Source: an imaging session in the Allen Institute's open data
# Cells that fire when a mouse runs past nothing, and fall silent when the screen fills with motion

The mouse in this session ran for almost four minutes in front of an empty screen, first grey and then black. Most of the imaged neurons in its visual cortex were quiet, but a few dozen excitatory cells fired intensely. Then the screen filled with moving dots. The mouse hesitated and ran on for about eleven seconds more. In three of the four areas under the microscope, those neurons stopped within about half a second. They stayed nearly silent for the remaining 51 minutes, which the mouse spent almost entirely at rest. In the fourth area, several carried on until the mouse itself stopped.

The experiment was built to ask something else: whether cortex singles out a small patch that moves differently from its background. Here it hardly did, although most of the imaged cells looked beside the patch rather than at it. The two results share a theme. A screen full of moving dots recruits a large population of direction-tuned cells, and it shuts down two small populations that are very active when the visual field is mostly empty.

## The circuit and the experiment

Primary visual cortex (V1) receives the eye's signals through the thalamus and passes them to a ring of higher visual areas. Three of these were imaged together with V1: the anterolateral (AL), rostrolateral (RL) and anteromedial (AM) areas. Earlier work found that coherent motion is represented across many mouse visual areas, more strongly in those of the so-called dorsal stream (Sit and Goard, 2020). The same cortex also receives signals about running and arousal.

The animal was a five-month-old male whose excitatory neurons made the calcium indicator GCaMP6f. It was head-fixed on a running disc, with no task and no reward. Each area was imaged at two depths between 111 and 257 µm, roughly layer 2/3, about 9.5 times a second. This gave 757 neurons: 254 in V1, 153 in AL, 207 in RL and 143 in AM. Below, a "response" is the percentage rise in a cell's fluorescence, and "activity" is the summed size of its calcium events per unit time, a stand-in for firing.

The mouse first saw twelve minutes of small flashed gratings, which mapped each cell's receptive field, the part of the scene it responds to. Position-specific activity appeared 0.1 s after each flash and peaked at 0.2 s. Two minutes each of large gratings, grey screen and black screen followed. Then came 2,024 one-second trials of moving dots, separated by half-second gaps. These showed a small central patch alone, a uniform full screen, or a patch moving in a different direction from its background. The share of dots moving together, called coherence, was 100%, 60% or occasionally zero.

The mouse ran for 53% of the mapping period and 99% of the black screen, but only 1% of the dot period. The findings on motion therefore describe a resting animal.

## Moving dots switch off the cells that fire during running

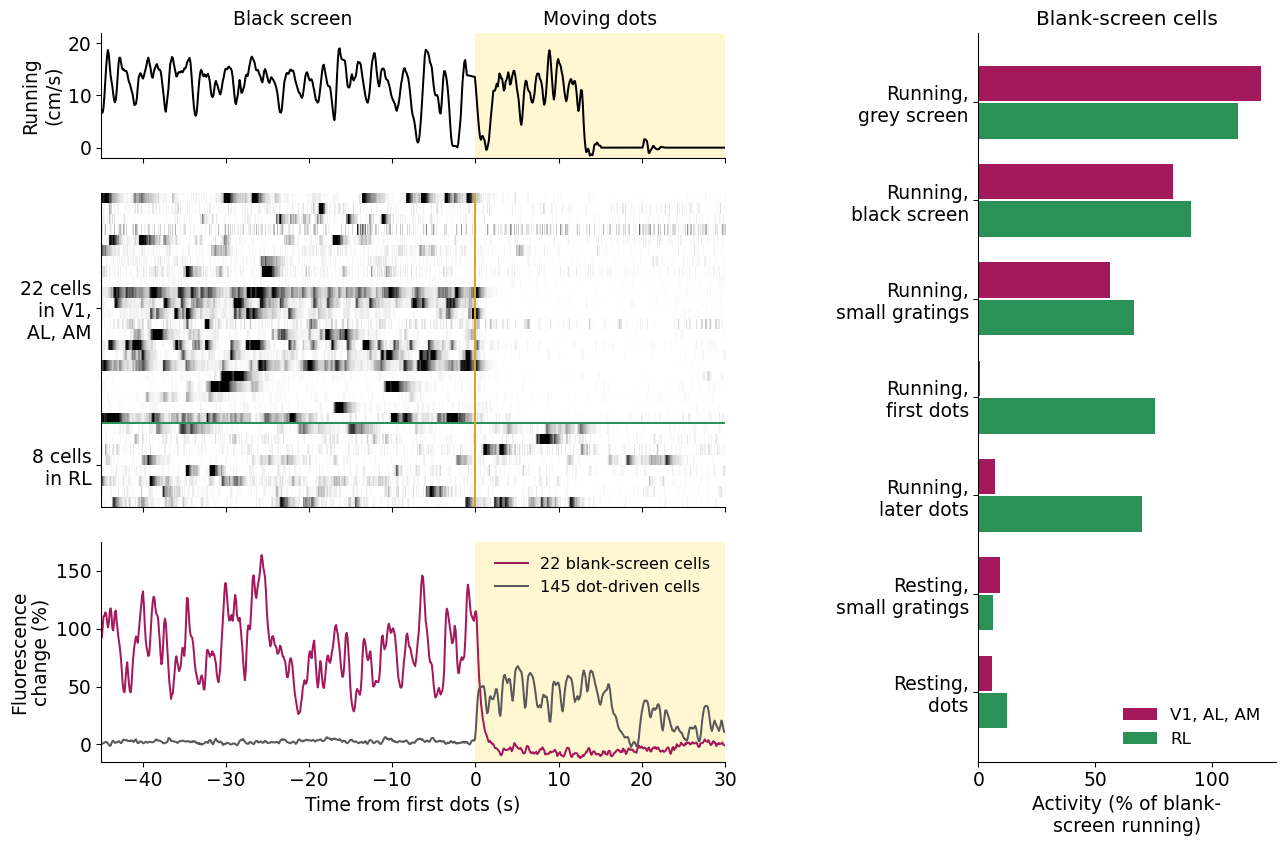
Thirty neurons, 4% of the sample, were strongly active while the mouse ran before the blank screen, many of them in bursts. Each averaged a fluorescence rise of more than 20%, and over three times its resting level. Nine lay in V1, ten in AL, three in AM and eight in RL. In the last 20 seconds of blackness, a stretch not used to pick them, these blank-screen cells produced 41% of all recorded activity. During earlier rest their share was 5%.

The 22 cells outside RL averaged a 124% rise in fluorescence on grey and 76% on black, so as a group they needed little light. Small flashed gratings left them at 56% of their blank-screen activity as long as the mouse ran. When the dots began, their activity fell to 1%, although the mouse resumed running at 11.7 cm/s, against 12.3 before. No equally long stretch of blank-screen running had fallen below 60%. At the same moment 145 dot-driven cells, nearly silent until then, became strongly active.

The shutdown was more than a startle. The mouse ran again in short bouts about 35 and 46 minutes later, and the 22 cells reached only 7%, about their resting level. Those bouts were slow and brief. But equally slow running without dots gave 73%, and the first ten seconds of earlier bouts gave 76%. The silence outlasted each screenful of dots, persisting through the gaps and the few running trials with the patch alone. A shift of focus is an unlikely cause, because dot-driven neighbours brightened as these cells dimmed, and the drop was also present in their raw fluorescence.

A few of these cells may follow arousal more than footsteps. During ten seconds of standing between two runs on the grey screen the group kept 64% of its activity, against 5% in a calm grey interval earlier on. But three cells supplied nearly three-quarters of that, and the median cell kept less than a tenth of its running level.

Known circuitry offers a possible mechanism. Running activates VIP interneurons, which inhibit somatostatin interneurons and so can release excitatory cells. Strong, large stimuli do the reverse, suppressing VIP cells and driving somatostatin cells (Millman and colleagues, 2020). My guess is that the blank-screen cells are those most dependent on this release. They also resemble the "mismatch" neurons that respond when a running mouse is denied visual flow (Keller and colleagues, 2012), an interpretation that is debated (Muzzu and Saleem, 2021). This session cannot show that they compute a prediction error. The dots were unrelated to the mouse's movement, and they changed the screen's brightness and contrast as well as its motion.

## RL keeps its running signal when the scene changes

The eight blank-screen cells in RL, all in its deeper plane, behaved differently. As a group they kept 75% of their activity during the first run with dots and 70% during later runs. They fell to 12% when the mouse rested in front of the same dots. Across all running with dots, the median RL cell kept 75% and the median cell elsewhere kept 5%. RL was not uniform: four cells were undiminished, three were reduced and one was silenced.

The wider populations point the same way, less sharply. A pattern of RL activity that marked running during the mapping period also identified 92% of the seconds of blank-screen running and 68% of the seconds of running with dots. It wrongly flagged 16% of resting seconds. The corresponding V1 pattern caught only about half of the blank-screen running, and its success with dots varied widely with how the cells were weighted. V1 had not lost the signal, since a pattern learned during the dots themselves caught nearly all the running in other bouts, with about as many false alarms as RL. The cells that signal running in V1 thus seem to change with what is on the screen, while RL holds a more constant signal.

RL borders somatosensory cortex, and input from the body or whiskers could sustain these cells whatever the eye sees. A duller possibility is that the dots drove this part of RL too weakly to recruit much inhibition. AM was also weakly driven, and its three cells were still silenced. But when the dots first appeared, the mesh of fibres around the cells brightened by only 1.5% in deep RL, against 4.5% in AM and about 10% in V1 and AL, so both explanations remain open. The contrast rests on eight neurons and about half a minute of running, so it needs repeating.

## Lone-patch cells are suppressed by any background

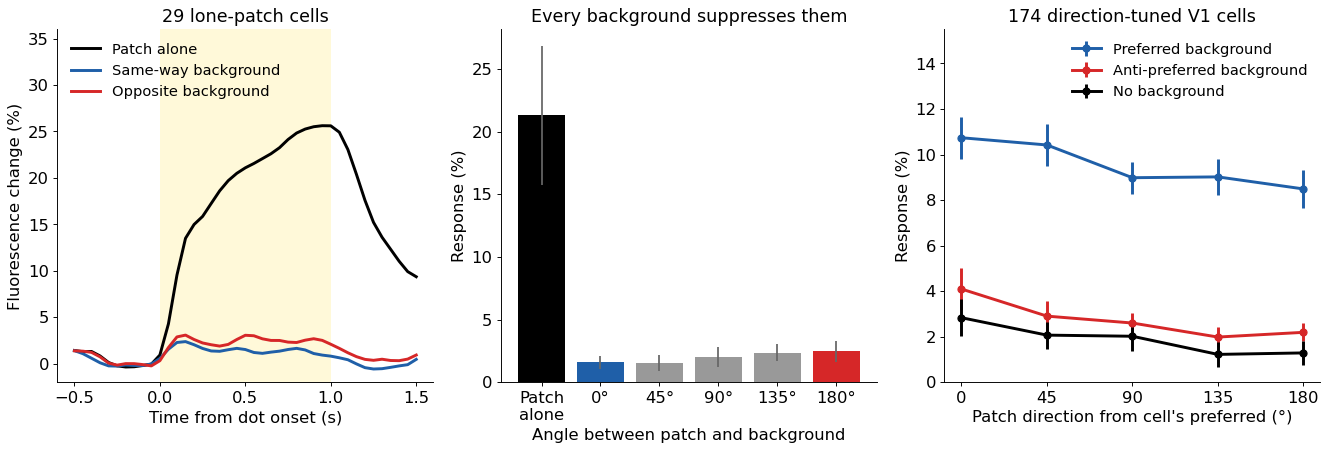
A second small population responded strongly to the patch only when it stood alone. There were 29 such cells: 16 in V1, six in RL, four in AM and three in AL. Shuffled trials yielded fewer than one on average. Only one was also a blank-screen cell. In V1, those with mapped receptive fields were centred a median of 7° from the middle of the patch, compared with 17° for other cells.

On trials not used to select them, lone-patch cells responded by 21% on average. The median cell gave about 11%, and the strongest, in AM, exceeded 100%. Adding a background that moved the same way cut the average to 1.6%. A background moving the opposite way left 2.5%, which was not reliably different. The median cell lost 81% of its response to a conflicting background. The large early response simply never appeared, so suppression acted as fast as this method can resolve. The surrounding mesh of fibres preferred the full screen, so its stray light cannot explain the pattern.

These cells were also largely indifferent to direction within the patch. At most two were tuned, and incoherent dots drove the group as well as coherent ones (22%). They seem to report that something small is there on an otherwise empty screen.

Somatostatin interneurons, which pool activity over a wide region, are known to contribute to such surround suppression in V1 (Adesnik and colleagues, 2012). Pooling across cells of every direction preference would explain why the background's direction hardly mattered. Adding a background also removes the visible edge of the patch, so loss of that edge may contribute.

## On average, V1 adds patch and background together

In the superior colliculus of the midbrain, superficial excitatory neurons are suppressed by a surround moving with the centre and boosted by one moving against it (Barchini and colleagues, 2018). That makes a moving object stand out. The cortical cells here showed almost none of this.

As a group, the 174 V1 cells tuned to background direction combined the two regions roughly by addition, as the nearly parallel lines in the right-hand panel above show. Turning the patch from roughly the opposite direction to a cell's preferred one added 1.9 percentage points on the preferred background. It added 2.0 on the anti-preferred background and 1.6 with no background. The same change in the background added about 6.6 points. Ten cells supplied about half of the patch's effect, so the sum need not describe each cell.

Average V1 responses were 4.6% whether patch and background agreed or conflicted. Once the number of cells tested is allowed for, at most four neurons in the whole sample reliably preferred strong conflict, while about ten preferred uniform motion. Detectors of conflict were therefore rare at best. The V1 population could tell conflict from uniform motion with only 61% accuracy, against 50% by chance.

The simplest explanation is that these cells sum motion over a region larger than the patch. Placement also matters. The typical receptive field lay 16° from the patch centre in V1, about 26° in RL and AM, and 34° in AL. The higher areas were therefore poorly placed to see the patch, and their failure says little. Yet even among the 32 V1 cells centred within 10° of it, 24 were tuned to the background's direction and only five to the patch's.

## Direction is spread across many cells and scales with coherence

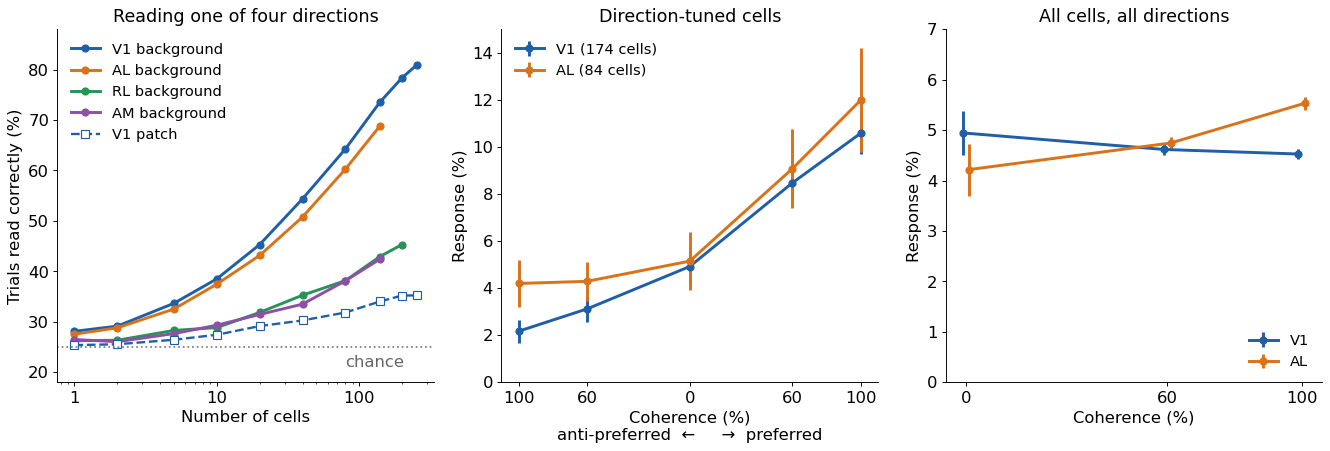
Tuning to background direction was present in 69% of V1 cells, 55% in AL, 25% in RL and 22% in AM. Single cells were poor witnesses on any one trial. With four directions to choose from, ten random V1 cells gave the right answer on 39% of trials, 40 cells on 54%, and all 254 on 81%. With 140 cells from each area, V1 reached 74%, AL 69%, RL 43% and AM 42%. The direction of the patch inside a background was far less legible, at 35% from all of V1, although this exceeded every shuffle.

Eye and wheel movements alone gave 32% for background direction, so the mouse did react slightly to the motion. V1 still gave 81% on trials without wheel movement. The weak showing of RL and AM may reflect the single dot speed used or the particular spots imaged.

Tuned V1 cells responded by 4.9% to incoherent dots. Full coherence raised this to 10.6% in the preferred direction and lowered it to 2.2% in the opposite one. At 60% coherence the gap between the two directions was 64% of its full size in V1 and 61% in AL. This is what cells would do if they simply counted the dots moving their way.

In V1 the gains and losses cancelled, leaving the population average at 4.9%, 4.6% and 4.5% as coherence rose. In AL the average climbed from 4.2% to 4.7% to 5.5%, but just three cells carried that climb. Each gained more than 40 percentage points from partial to full coherence, and without them the climb vanished. A high firing threshold could give these few cells their steep preference for fully coherent motion, but that is a guess.

Repetition wore little of this away. The median responsive cell in V1 and AL responded at least as strongly in the last ten minutes as in the first. Diagonal backgrounds, shown eight times less often than horizontal or vertical ones, evoked no extra response.

## Running pushes neighbouring cells in opposite directions

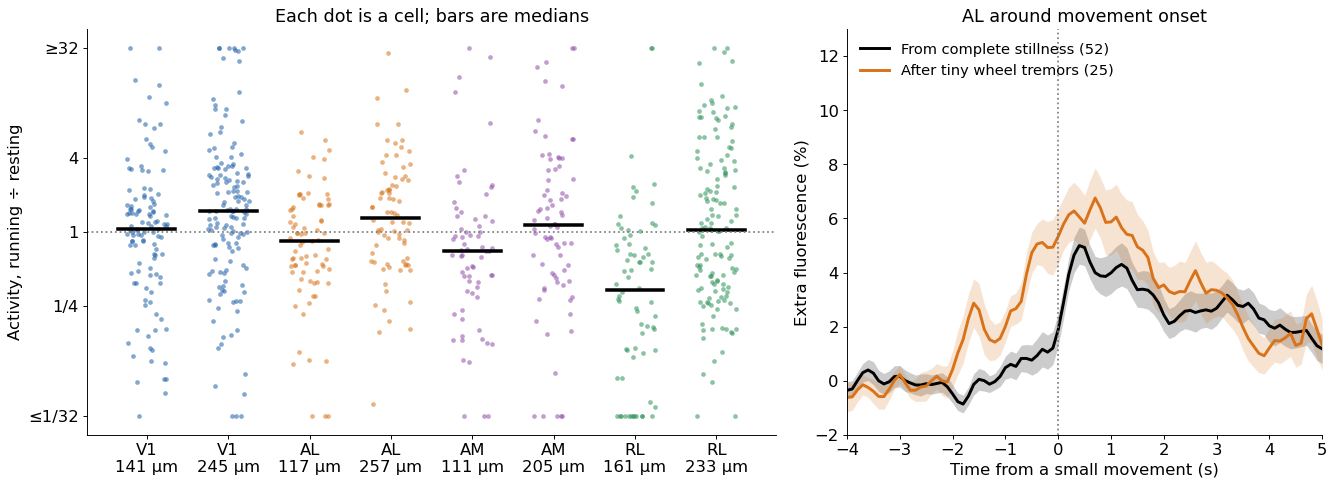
During mapping, the median neuron was equally active running and resting. That hides large individual changes: 28% of cells at least doubled their activity and 31% at least halved it. Two comparable periods of rest gave only 9–13% in each direction. The running came first and nearly all the rest afterwards, so slow change could contribute, but each cell's bias partly recurred in the later blank-screen run (rank correlation 0.39). Because the effects were so varied, 40 random cells told running from rest with 68% accuracy from one second of activity, 140 with 81%, and all 757 with 96%. The whole population told early from late within either state with only 56–61% accuracy.

In every area the deeper cells gained more from running than the shallower ones, though each depth was sampled at a single spot. The median ratios of running to resting activity, shallow then deep, were 1.06 and 1.49 in V1, 0.84 and 1.31 in AL, 0.69 and 1.13 in AM, and 0.33 and 1.03 in RL. Only the RL difference clearly recurred on the blank screen. In upper RL, 55 of 70 cells were less active during running. They recovered only partly during brief pauses, and fully once the run ended. Only 72 µm deeper lay the cells with the steadiest running signal. Inhibition driven by those deeper cells is one possible link, though nothing here tests it.

Running also seemed to amplify vision. In the twelve later trials with both running and a full screen of dots, dot-driven cells were 3.6 times as active as at rest in V1 and 3.3 times in AL. Only about 60% of them rose, so the size of this gain is uncertain.

## Cortex rises with small movements, with little sign of anticipating them

Full running bouts were too few to study their beginnings, but the mouse made 77 small, isolated movements of the disc during the dots. Averaged together, these seemed to be foretold by a rise in V1 and AL starting 0.8–1.0 s earlier.

That lead came mostly from 25 movements preceded by tiny tremors of the wheel. Before the 52 that began from complete stillness, fluorescence rose by only 0.1 percentage points in V1 and 0.8 in AL, neither reliably. After those same onsets it rose by 2.8 points in V1 and 4.3 in AL, peaking at 0.3–0.4 s. This approaches the average response to a full screen of dots. RL again split by depth: across all 77 movements its deeper cells rose by 2.0 points while its upper cells fell by 0.9. Only the fall was reliable after starts from stillness.

The early rise therefore probably reflects a mouse that has already begun to stir. The later surge could come from arousal, from a copy of the motor command, or from the change in retinal input, because the eyelids narrowed briefly with these movements.

## What this session suggests

In this one mouse, the cells that expressed the animal's state changed with the scene. On an empty screen, running or the arousal that goes with it drove a few cells very hard. In the half minute of running with dots, those cells were silent outside RL, and running instead seemed to boost the cells that saw the motion. A full screen also suppressed the cells that respond to a lone patch, whichever way the background moved. One broadly tuned inhibitory circuit, engaged by large stimuli, could account for both kinds of silencing, although its hold on the blank-screen cells would have to outlast the stimulus. No interneurons were recorded, so that remains a hypothesis. Pupil tracking also failed, which leaves running and arousal largely unseparated.

